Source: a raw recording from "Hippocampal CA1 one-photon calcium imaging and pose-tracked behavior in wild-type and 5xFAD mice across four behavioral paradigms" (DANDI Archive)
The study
The collection has 201 sessions from 47 mice in open fields and a contextual fear task. It was made for asking how CA1 cells represent place, movement, objects and context across days, genotypes (wild-type, 5xFAD Alzheimer's model) and treatments (saline, NMDA-receptor blocker MK-801).

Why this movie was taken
It is one memory-test session among many, not chosen for its content. Mouse F06, 5xFAD male, 11 months, moves freely in the chamber it first explored two weeks earlier; 7 days earlier it received a footshock there, then MK-801 (0.3 mg/kg). No shock or injection today. Dorsal CA1 is imaged through a GRIN lens; virally expressed GCaMP6s brightens as calcium rises. Left: fluorescence, fixed contrast. Right: local dF/F above each pixel's 30th percentile in the clip, diffuse background subtracted, 0 (black) to +81.9% (white); field-wide changes show only on the left. The clip covers 59.43 s, starting 169 s into the session; 178 frames, about 0.34 s apart, each averaging 10 raw frames, so fast events are blurred. Pixels 2.5 µm; rigid motion correction; no bleaching correction. Orientation may be rotated or mirrored. Behaviour was scored separately and is not shown.

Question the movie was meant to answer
Which CA1 cells are active, where and when, during re-exposure to the chamber, and does activity vary with movement or freezing?

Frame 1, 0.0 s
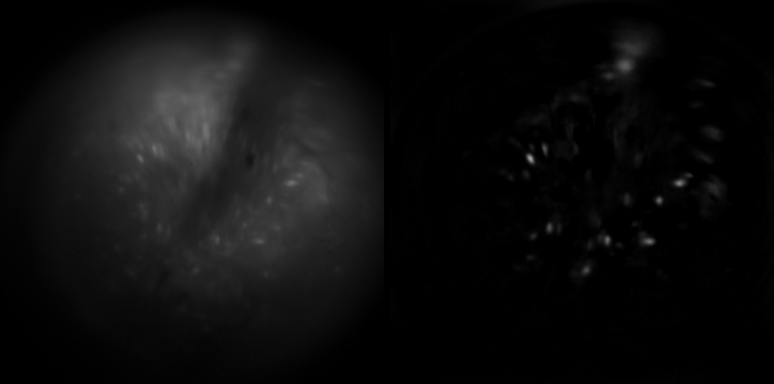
Dorsal CA1 pyramidal cells integrate input from CA3 and entorhinal cortex. When one fires a burst, calcium enters mainly through voltage-gated channels, with NMDA receptors contributing at synapses, and GCaMP6s in its soma brightens, then fades over a second or more. In other work, these cells fire sparsely, many at particular places, so different ensembles represent different locations and contexts. Here the mouse is back where it was shocked a week ago. MK-801 should have cleared long since, so any remaining effect would lie in how the memory was stored. At 11 months, 5xFAD mice typically carry heavy amyloid, which in other amyloid models can leave some neurons silent and others hyperactive.

At this moment a sparse, scattered subset is active: roughly a dozen compact, soma-sized spots stand clearly above their own baselines, on both sides of a dark oblique band that is probably a blood vessel absorbing light. Most of the labelled layer is near baseline, though silent cells are hard to see against the diffuse glow of out-of-focus tissue. The broad, soft signal near the band's upper end probably comes from active cells or processes outside the focal plane. One frame cannot tell rising calcium from decaying calcium, nor link it to movement or freezing.

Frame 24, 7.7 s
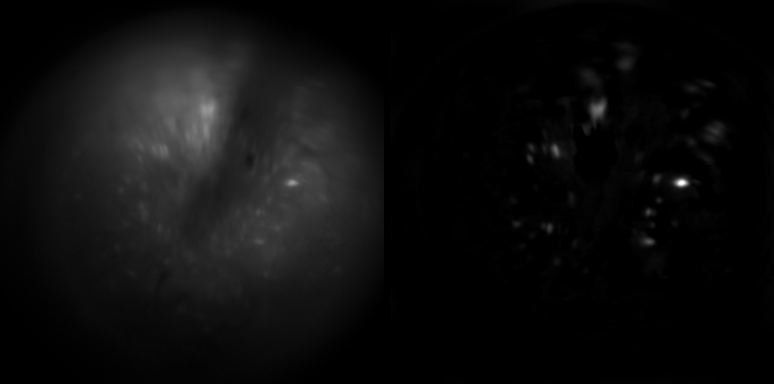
The active ensemble turns over within seconds, as different CA1 cells fire and fall quiet at different times. A cell left of the vessel is brightest at 1.3-2.0 s, then fades. Small groups low on both flanks are most active around 3.4-4.7 s and then weaken, while most of the cells at the bottom of the field have gone quiet.

The strongest event is in a soma right of the vessel: modestly active at the start, weakest near 4.0 s, it brightens again from 4.7 s and dominates by 5.4 s. That suggests a fresh, strong burst or train; its persistence at 7.7 s could be continued firing or slow GCaMP6s decay.

The diffuse signal at the vessel's upper end has mostly faded, while a new patch builds on its left flank from 6.0-6.4 s. It is broader than one soma, so it probably blends overlapping or out-of-focus cells. In the separate behaviour score the mouse freezes at 0.8-2.6 s and again at 5.6-7.8 s. The bright soma began before the second bout, but the patch builds inside it, so CA1 activity does not need movement; few other cells are recruited while the mouse is still.

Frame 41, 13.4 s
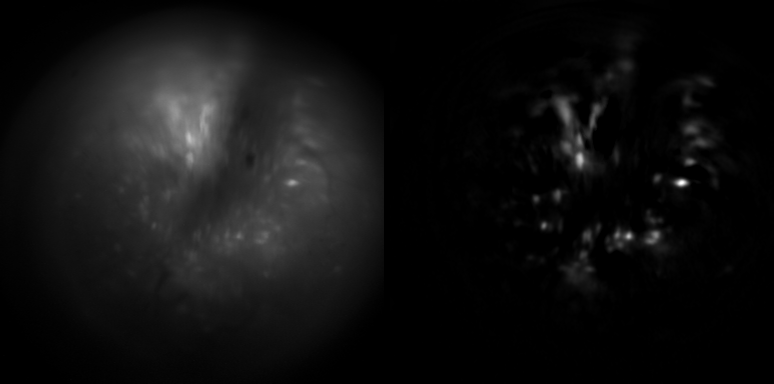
CA1 shifts from staggered firing of individual cells to a near-simultaneous rise in several groups. The strong soma right of the vessel stays bright for the whole interval, dipping near 9.7 s and recovering by 10.7 s. A single GCaMP6s transient should have faded by now, so repeated firing or sustained calcium elevation is likelier than slow decay. The patch on the vessel's upper left flank and a cell near its lower end both peak near 9.1 s. By 10.7 s, a ring-like source lower on the right flank has switched on; it is wider than one soma, so it probably combines neighbours or a defocused cell, and it then declines slowly.

Between 12.8 and 13.4 s, elongated sources on the upper left flank, somata near the vessel's lower end and patches at the right edge brighten together. The separate score has the mouse freezing from 10.1 to 12.1 s and then moving strongly. The group rise therefore follows movement onset by about a second, which fits shared input during movement, whereas the ring-like source joined during freezing. The streaks could be dendrites or blended cells; the unmoved bright soma argues against lateral motion, but not a focus shift.

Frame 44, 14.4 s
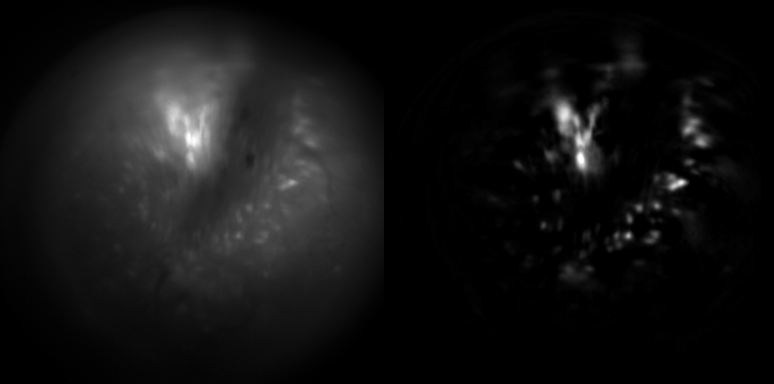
CA1 keeps recruiting cells, but in steps over about a second, so this is not one brief synchronous burst. The V-shaped group on the vessel's upper left flank climbs steadily to its brightest level yet, and the right-edge patches strengthen and then hold, suggesting continued firing. The long-active soma right of the vessel dims slightly while sources beside it switch on from 13.8 s, so the compact spot becomes an oblique cluster as neighbours join it. At 14.4 s several somata between that cluster and the vessel's lower end stand out, only one of them faintly visible at 14.1 s. So quick an onset fits fresh spike bursts.

Meanwhile, cells low on the left flank fade. Opposite changes in cells that stay in place make a uniform focus shift less likely, though local movement remains possible. The V's fixed outline fits dendrites or overlapping cells. The mouse is scored as moving throughout, so staggered recruitment could reflect changing place-related or speed-related input; neighbouring CA1 cells often represent unrelated places, and its position is not known.

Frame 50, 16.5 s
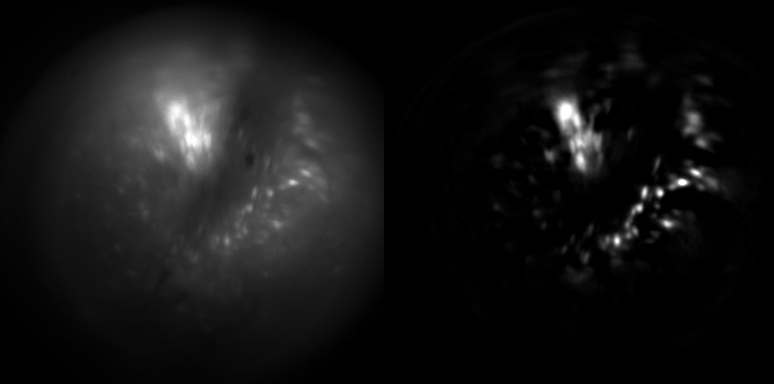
CA1 recruitment now concentrates on the vessel's right flank, where separate somata switch on over about two seconds and form an arc. Two mid-arc cells brighten strongly by 15.1 s, sources at the outer end join from 15.4 s, and cells at the lower end and another mid-arc soma follow around 16.1 s. This order runs in no single direction, so it fits individually timed bursts better than a travelling wave. Early cells largely stay bright as others join, through continued firing or slow GCaMP6s decay, so the visible arc overstates how many fire together. Its shape may partly reflect where the cell layer crosses focus, and a local focus shift remains possible.

The V-shaped group now splits: its upper left end strengthens, its right arm fades and streaks fill in beside its stem. This weakens my earlier suggestion of one cell's dendrites; several overlapping cells or processes are likelier. The mouse is scored as moving throughout, so a population burst at rest is unlikely. Place-related or speed-related input could drive this clustering, as could amyloid-related hyperactivity, but this clip cannot separate them.

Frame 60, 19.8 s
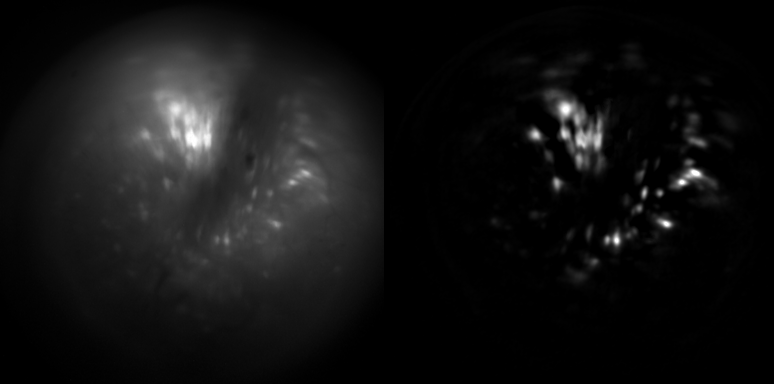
CA1 activity now thins and redistributes: few cells join while the arc breaks up cell by cell. Mid-arc somata fade gradually over about three seconds, as expected when bursting stops or slows and GCaMP6s decays. The soma at the arc's lower end, the one just outside the arc and the outer-end pair stay bright, so they probably keep firing. A second soma beside the lower-end cell strengthens by 19.1 s. These different time courses among neighbours support separately driven cells and make a shared local focus shift less likely.

On the left flank, the dominant upper source weakens while the group's right arm brightens again from 18.1 s, so the group resolves into several parallel, elongated sources; this further supports multiple cells or processes. Farther left, two separate cells emerge by 18.8 s, and the upper one keeps climbing to 19.8 s, suggesting a train of spikes. The arc starts fading while the mouse still moves, whereas the two left cells switch on as scored freezing begins at 18.7 s and one climbs through it. So stopping did not cause the whole handover, and some CA1 cells fire at rest.

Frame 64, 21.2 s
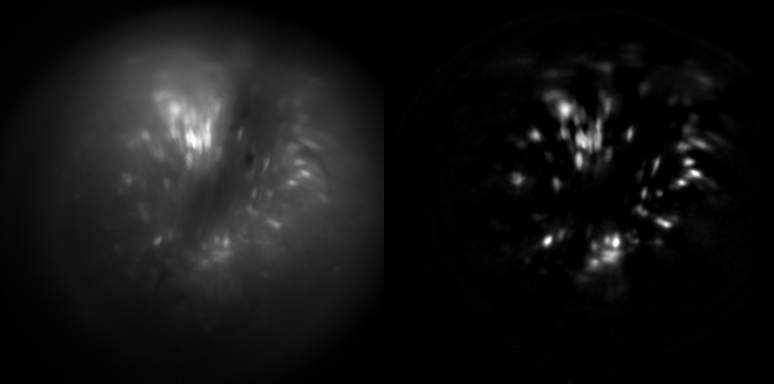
CA1 begins a new, widespread recruitment after a near-steady moment up to 20.1 s. A soma at the foot of the V-shaped group and a small cell beside the upper vessel brighten by 20.5 s. A low left-flank cell and sources below the lower-end pair follow at 20.8 s and climb steeply to 21.2 s, when a ring-like source far left also appears. These rises of one or two frames fit new spike bursts, staggered over about a second on both sides of the vessel. The broad signal below the pair probably blends somata with defocused cells.

Meanwhile, the upper left-flank cell that had been climbing and several mid-arc somata fade, while the brightest lower-end soma persists, so the new ensemble overlaps the old one. Stable positions and these opposite trends argue against a uniform focus shift. Scored freezing ends at 19.8 s and the body then moves more than at any other time in the clip so far, so this recruitment, like the one near 13 s, starts within about a second of movement onset. That favours input tied to movement or a change of place over bursts at rest.

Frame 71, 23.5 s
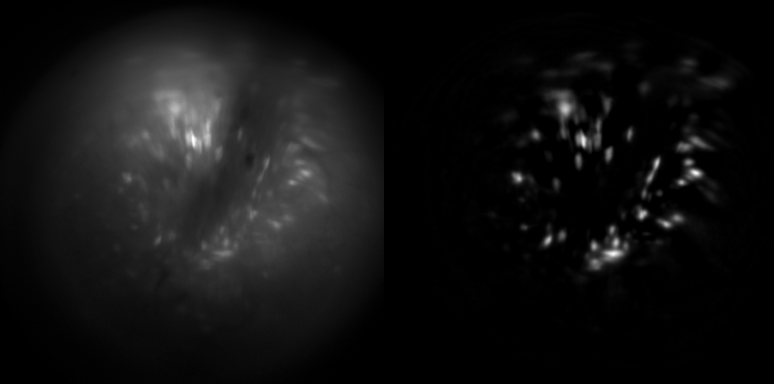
CA1 activity continues to turn over rather than ending together. Below the vessel's lower end, the broad signal resolves into several somata: a horizontally elongated one becomes brightest by 21.8 s as a small neighbour switches on above the earlier pair. The surrounding haze then fades, supporting the earlier idea of somata mixed with defocused signal.

Beside the vessel on the right, a spindle-shaped source becomes a thin, nearly continuous oblique line between 21.8 and 22.5 s. Its middle then fades faster than its upper end. This could be calcium entering a dendrite during spiking, or a row of adjacent cells filling in; a small local focus change might also contribute. The frames cannot tell which way any signal travelled.

Nearby, a vessel-side soma strengthens from 21.5 s, and another joins the fading soma just outside the former arc at 23.5 s. On the left flank, the V-shaped group and low cell fade over one to two seconds, consistent with slowing bursts and GCaMP6s decay, while a far-left source strengthens by 22.5 s. Most of these cells switch on while the mouse moves; freezing is scored from 22.9 s, and the soma joining at 23.5 s shows that recruitment slows but does not stop.

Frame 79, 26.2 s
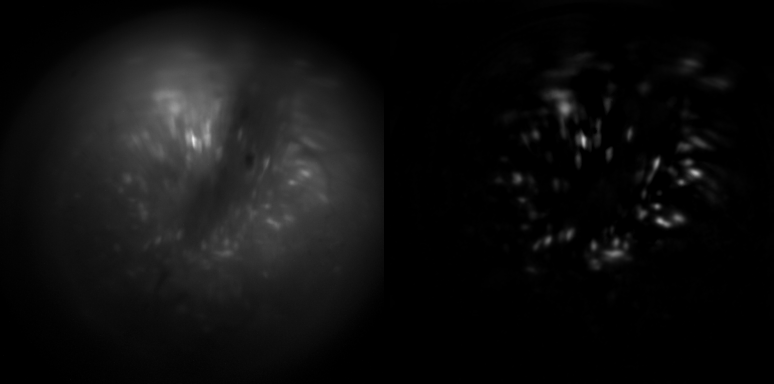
CA1 activity is now subsiding across most of the ensemble, with only a few cells newly recruited. Somata below the vessel's lower end, the V-shaped group and the far-left source dim together over two to three seconds, while the diffuse glow in the raw fluorescence also falls. The smooth, slow decline fits reduced firing across in-focus and out-of-focus cells, followed by GCaMP6s decay; bleaching would rarely act this fast.

Against this trend, the newer soma outside the former arc strengthens until about 24.2 s, its older neighbour brightens again until about 25.2 s, and a small cell switches on between them and the fading vessel-side soma by 24.8 s. Low on the left flank, a neighbouring source brightens at 24.8 s, then a fainter one beyond it by 25.9 s. These local rises argue against a purely optical dimming.

The oblique line fades more in its lower part than at its upper end, which could reflect a soma with its dendrite or separate cells in a row. The mouse is scored as freezing only until 24.2 s and then moves again, yet the ensemble keeps dimming. A pause in movement alone therefore does not explain the decline; a change of place or of other shared drive could.

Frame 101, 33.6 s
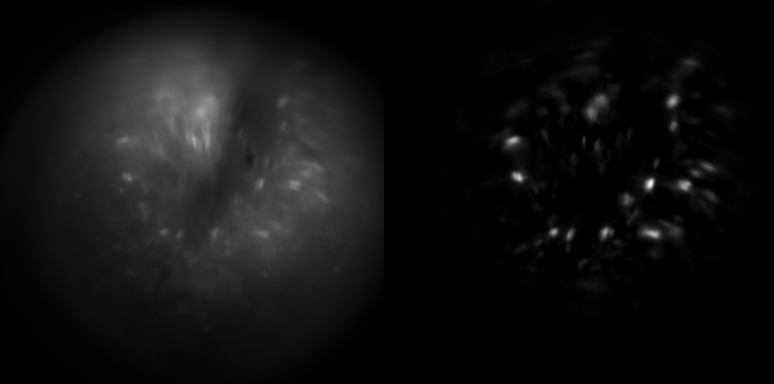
CA1 first sinks into a quiet spell, then recruits a new, widespread ensemble. Older somata keep fading to a low near 32.2 s, broken by weak events: two left-flank sources by 27.5 s, an elongated right-edge source around 29.9 s and a soma near the vessel's lower end at 31.2 s. Firing is sparse here rather than absent. The mouse is scored as moving for most of this lull, with freezing only at 30.0-31.0 s, so movement alone does not keep the ensemble active.

Between 32.2 and 33.6 s, roughly ten separated somata on both flanks brighten strongly, with a broad patch beside the upper vessel that probably blends cells. Most were faint or invisible at 32.2 s, although the lower-end soma seen at 31.2 s is among them. Such a concentrated rise suggests bursts under shared input; it comes while the mouse moves, one to two seconds after freezing ends, which makes a population event at rest less likely. A focus shift could contribute, but weak older sources persist in place.

A soma near the oblique line's foot is now among the brightest while the line's upper end stays dim, favouring separate cells over one soma with its dendrite.

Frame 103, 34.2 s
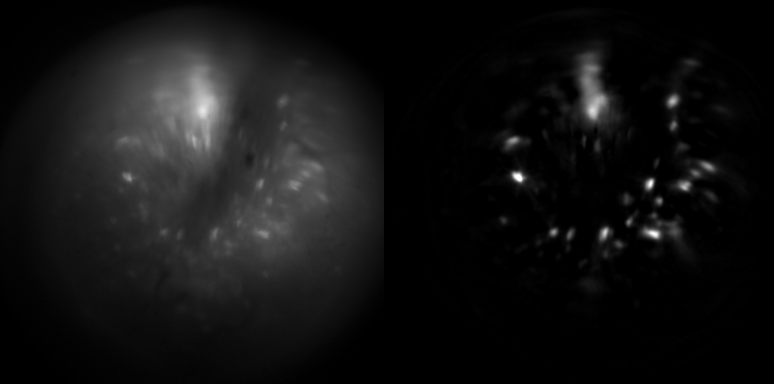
CA1 now adds a strong, diffuse event to the ensemble recruited just before. The broad patch beside the upper vessel intensifies, and a separate faint glow appears beyond it, toward the edge of the field, at 33.9 s. By 34.2 s the gap between them has filled, leaving a continuous column many somata long that is also clear in the raw fluorescence. Because both ends were active before the middle filled, a simple outward spread from the patch is unlikely; joint recruitment of many defocused cells or their processes is likelier. Amyloid-related hyperexcitability could contribute, but two frames cannot distinguish it from normal shared input.

Most somata recruited by 33.6 s hold steady in place, so movement of the whole field is unlikely, though a local focus change remains possible. Recruitment continues on a small scale: two small somata right of the lower vessel switch on, at 33.9 and 34.2 s. Low on the left flank, one soma strengthens while the cell above it fades, again showing separate firing.

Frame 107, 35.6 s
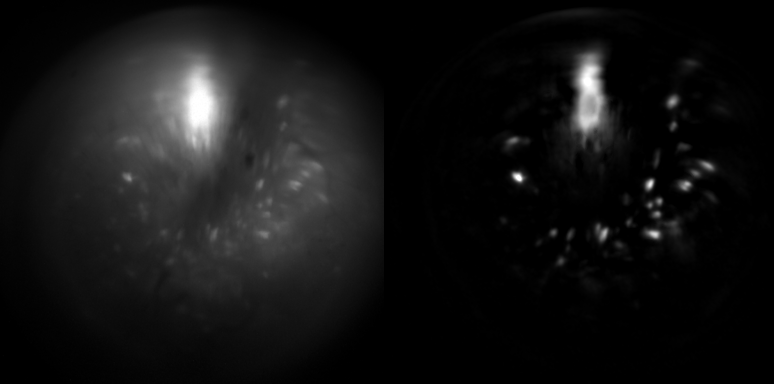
A local group of CA1 cells and processes beside the upper vessel is driving calcium ever higher, while most of the network carries on much as before. The diffuse column climbs at every step, first at its lower end and then along its length, until its core clips in the raw fluorescence. The hollow that appears in dF/F by 35.6 s therefore probably reflects saturation or background subtraction, not falling calcium. A rise sustained for about two seconds suggests prolonged firing or calcium entry across many defocused cells. Its lower edge extends slightly, through real recruitment or just brighter scatter. Amyloid-related hyperexcitability is possible, but a saline-treated wild-type mouse in the same test shows a comparable intense local event, so amyloid is not required. The event remains confined, with no sign yet of a field-wide seizure or spreading depolarization. It began while the mouse moved and keeps growing after freezing is scored from 34.9 s.

Elsewhere, the brightest somata hold or fade only slowly in place, arguing against a field-wide focus shift. By 35.3 s, new sources appear beside the vessel's lower-end soma, within the right-flank cluster and low on the left flank: small, separately timed bursts alongside the large event.

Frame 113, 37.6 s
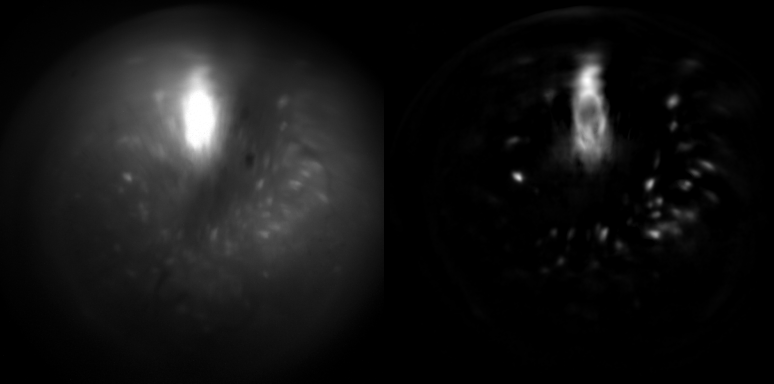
The intense calcium event beside the upper vessel is now extending along the vessel's left side toward the centre of the field. Its lower boundary creeps until about 36.9 s, then advances faster as separate streaks light up within it. Those streaks make added cells or processes likelier than brighter scatter alone, strengthening the case for real recruitment. The far upper end peaks around 36.3 s and then eases, so activity is shifting downward, although clipping hides the core's true time course.

The event spans about 140 by 270 µm and its edge moves roughly 30 µm/s, far slower than spikes travel along axons. Confined, plateau-like waves of 200-300 µm moving at 5-25 µm/s occur in CA1 after viral GCaMP6 expression, in wild-type and amyloid-model mice alike [PMC11265795]; here too, a wild-type mouse in the same test shows such a travelling event. A virally induced wave is therefore a strong candidate. Synaptic recruitment or build-up of potassium and glutamate could carry it, and a focal seizure-like discharge or early spreading depolarization remains possible without electrical recordings.

Beyond this zone, the bright left-flank soma and several lower somata dim in place, while diffuse patches beside the right-flank cluster strengthen from 36.6 s. The rest of CA1 is still active in separately timed groups.

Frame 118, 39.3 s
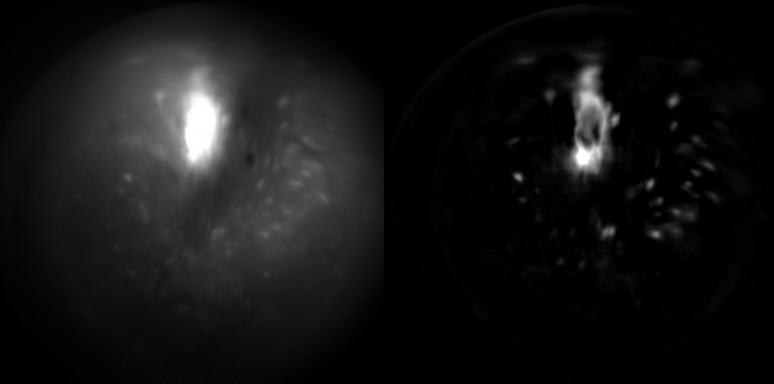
The calcium event beside the upper vessel both intensifies at its lower end and keeps advancing. A focus at its lower left edge brightens from 37.9 s and climbs through 39.3 s, becoming the strongest dF/F signal in the field. In raw fluorescence the event's lower edge still moves about 50 µm toward the field centre during these 1.7 s, mostly before 39.0 s, although background subtraction makes its faint border look almost still in dF/F. The far upper end keeps dimming, so the active zone is travelling rather than simply expanding in all directions. That fits a confined travelling calcium wave of the kind seen after viral GCaMP expression better than the concentric expansion typical of spreading depolarization; a focal seizure-like discharge remains possible but unproven. Cells or processes already weakly active at the focus are probably being driven much harder, by sustained firing or prolonged calcium entry.

A small source on the column's vessel side emerges by 38.3 s and strengthens, probably a cell recruited at its margin. Farther away, the left-flank soma and several lower somata keep fading, while sources near the vessel's lower end brighten by 38.9 s. Distant CA1 therefore still turns over separately and has not been silenced or entrained.

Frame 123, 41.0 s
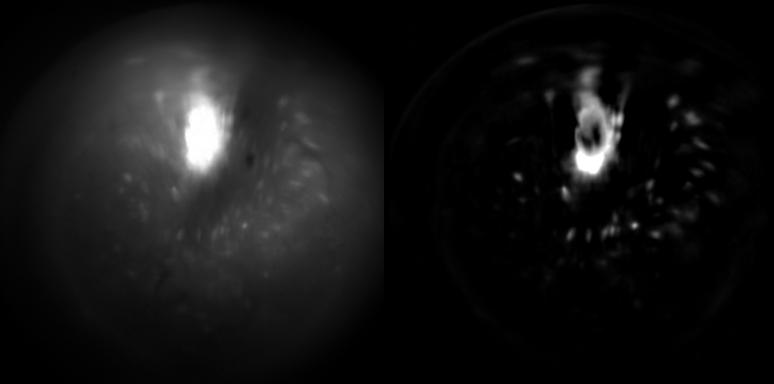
The calcium event beside the upper vessel recruits again after nearly a second of little change. From 40.3 s its intense lower focus widens toward the vessel, and by 41.0 s it fills the column's whole lower rim, while the far upper end keeps dimming. On the vessel-side margin, one small source becomes a short chain and a thin streak appears above it. Cells and processes there are probably being added in steps, so the front advances, pauses and advances again. Local excitation or potassium build-up could drive this; a virally induced calcium wave, a focal seizure-like discharge or an early depolarization all remain unproven. Scored freezing begins at 40.0 s, just before this step, but the event began while the mouse moved, so neither state explains it.

Across a dark gap, a row of separate somata near the vessel's lower end brightens between 40.0 and 40.6 s. A soma just below the event and a compact one right of the row follow by 41.0 s. The gap argues against simple contiguous spread, but not against synaptic recruitment or independent shared input. Several right-flank somata and the left-flank soma fade meanwhile, so distant cells still follow their own time courses.

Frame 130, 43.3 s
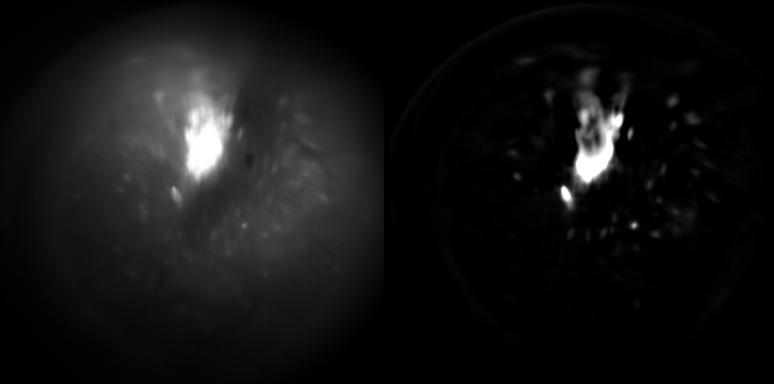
The calcium event beside the upper vessel is migrating: its older, upper part is now recovering while its lower and vessel-side parts intensify. From 41.3 to 42.3 s the bright lower rim thickens and climbs the vessel-side margin until it merges with the chain of small sources. The leading edge almost stops after about 41.6 s, while the recovering rear edge keeps moving down at very roughly 20 µm/s, so the active zone shortens. In raw fluorescence, the top of the core falls out of clipping by 42.6-43.3 s and resolves into streaks, so calcium there is probably falling as firing or calcium entry eases. Mottled structure also fills the dF/F hollow, supporting clipping as part of its cause. Advance with recovery behind it fits a confined travelling wave, whether virally induced, seizure-like or depolarizing, still without electrical proof.

The soma just below the event brightens steadily through 43.3 s, probably through sustained firing, and a small source across the margin emerges from 42.6 s. Both are separate from the main mass, suggesting synaptic recruitment or independent bursts. Distant activity thins: the lower row and many right-flank somata fade and hardly any new cells join. The mouse is frozen for most of this interval, so immobility could account for this, as could inhibition from the event.

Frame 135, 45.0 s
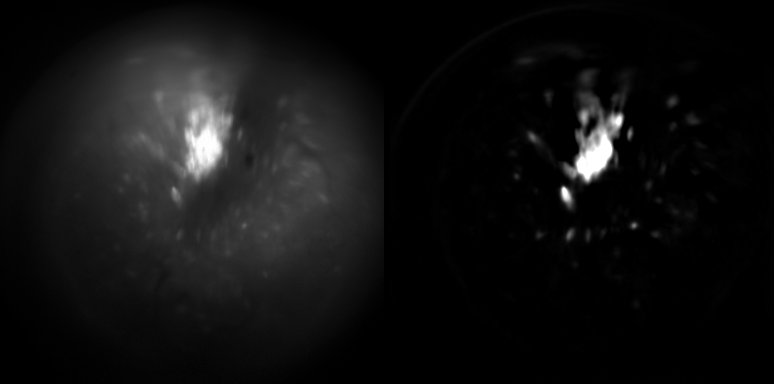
The event beside the upper vessel is easing through much of its core, while a few cells or processes join at its lower left margin. In raw fluorescence, the clipped area breaks into separate streaks, strongly by 44.7 s, and the lower edge begins to draw back, so calcium is probably falling as firing or calcium entry wanes. The dF/F hollow fills even as raw fluorescence drops, which is release from clipping and background subtraction rather than new activity in the core.

Left of the event, an oblique streak emerges by 44.7 s and strengthens by 45.0 s, when a lobe appears at the event's lower left edge with only a faint link between them. The outer part appeared first, which argues against simple outward spread from the core; a dendrite or a line of separately driven cells could explain it. The soma below the event stays bright, while two cells at the left end of the lower row brighten from 44.7 s. Distant CA1 can therefore still recruit cells separately, but it is now at its quietest, with only a handful of distant sources well above baseline. The mouse is frozen for most of this time, so this lull could be immobility or an effect of the event; there is no evidence of a field-wide seizure.

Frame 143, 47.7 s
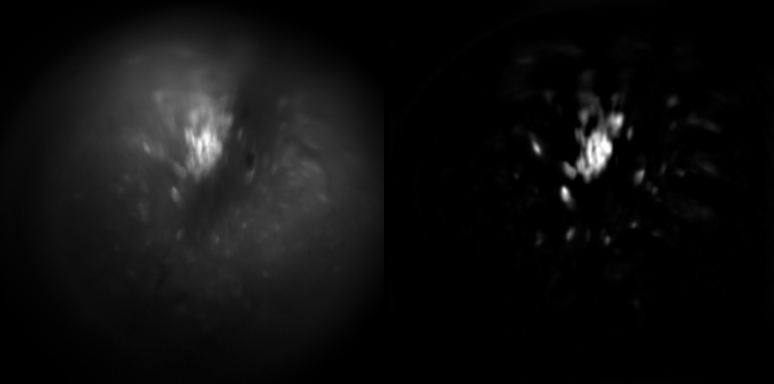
The calcium event beside the upper vessel is now clearly subsiding. Its core dims in both raw fluorescence and dF/F, so this is a real fall rather than an effect of clipping or background subtraction. The decline is gradual over nearly three seconds and exposes separate streaks in place, as expected when many cells or processes reduce firing or repolarize, pumps clear calcium and GCaMP6s decays. The border draws back.

To its left, the oblique streak nearly disappears by 46.0 s, then a compact source lights up slightly lower along it at 46.3 s and strengthens by 46.7 s. That favours separate cells over one continuous dendrite.

By 46.7 s, a spindle-shaped source and smaller neighbours across the vessel switch on together with a lower-row soma; elongated right-edge patches follow by 47.3 s. The soma below the event stays bright. These cells switch on while the mouse is scored as freezing (46.3-48.0 s), so CA1 still fires at rest. Distant activity nevertheless remains sparser than in most earlier freezing, so a partial dampening after the event cannot be excluded. Complete silencing, as often follows spreading depolarization, is not seen.

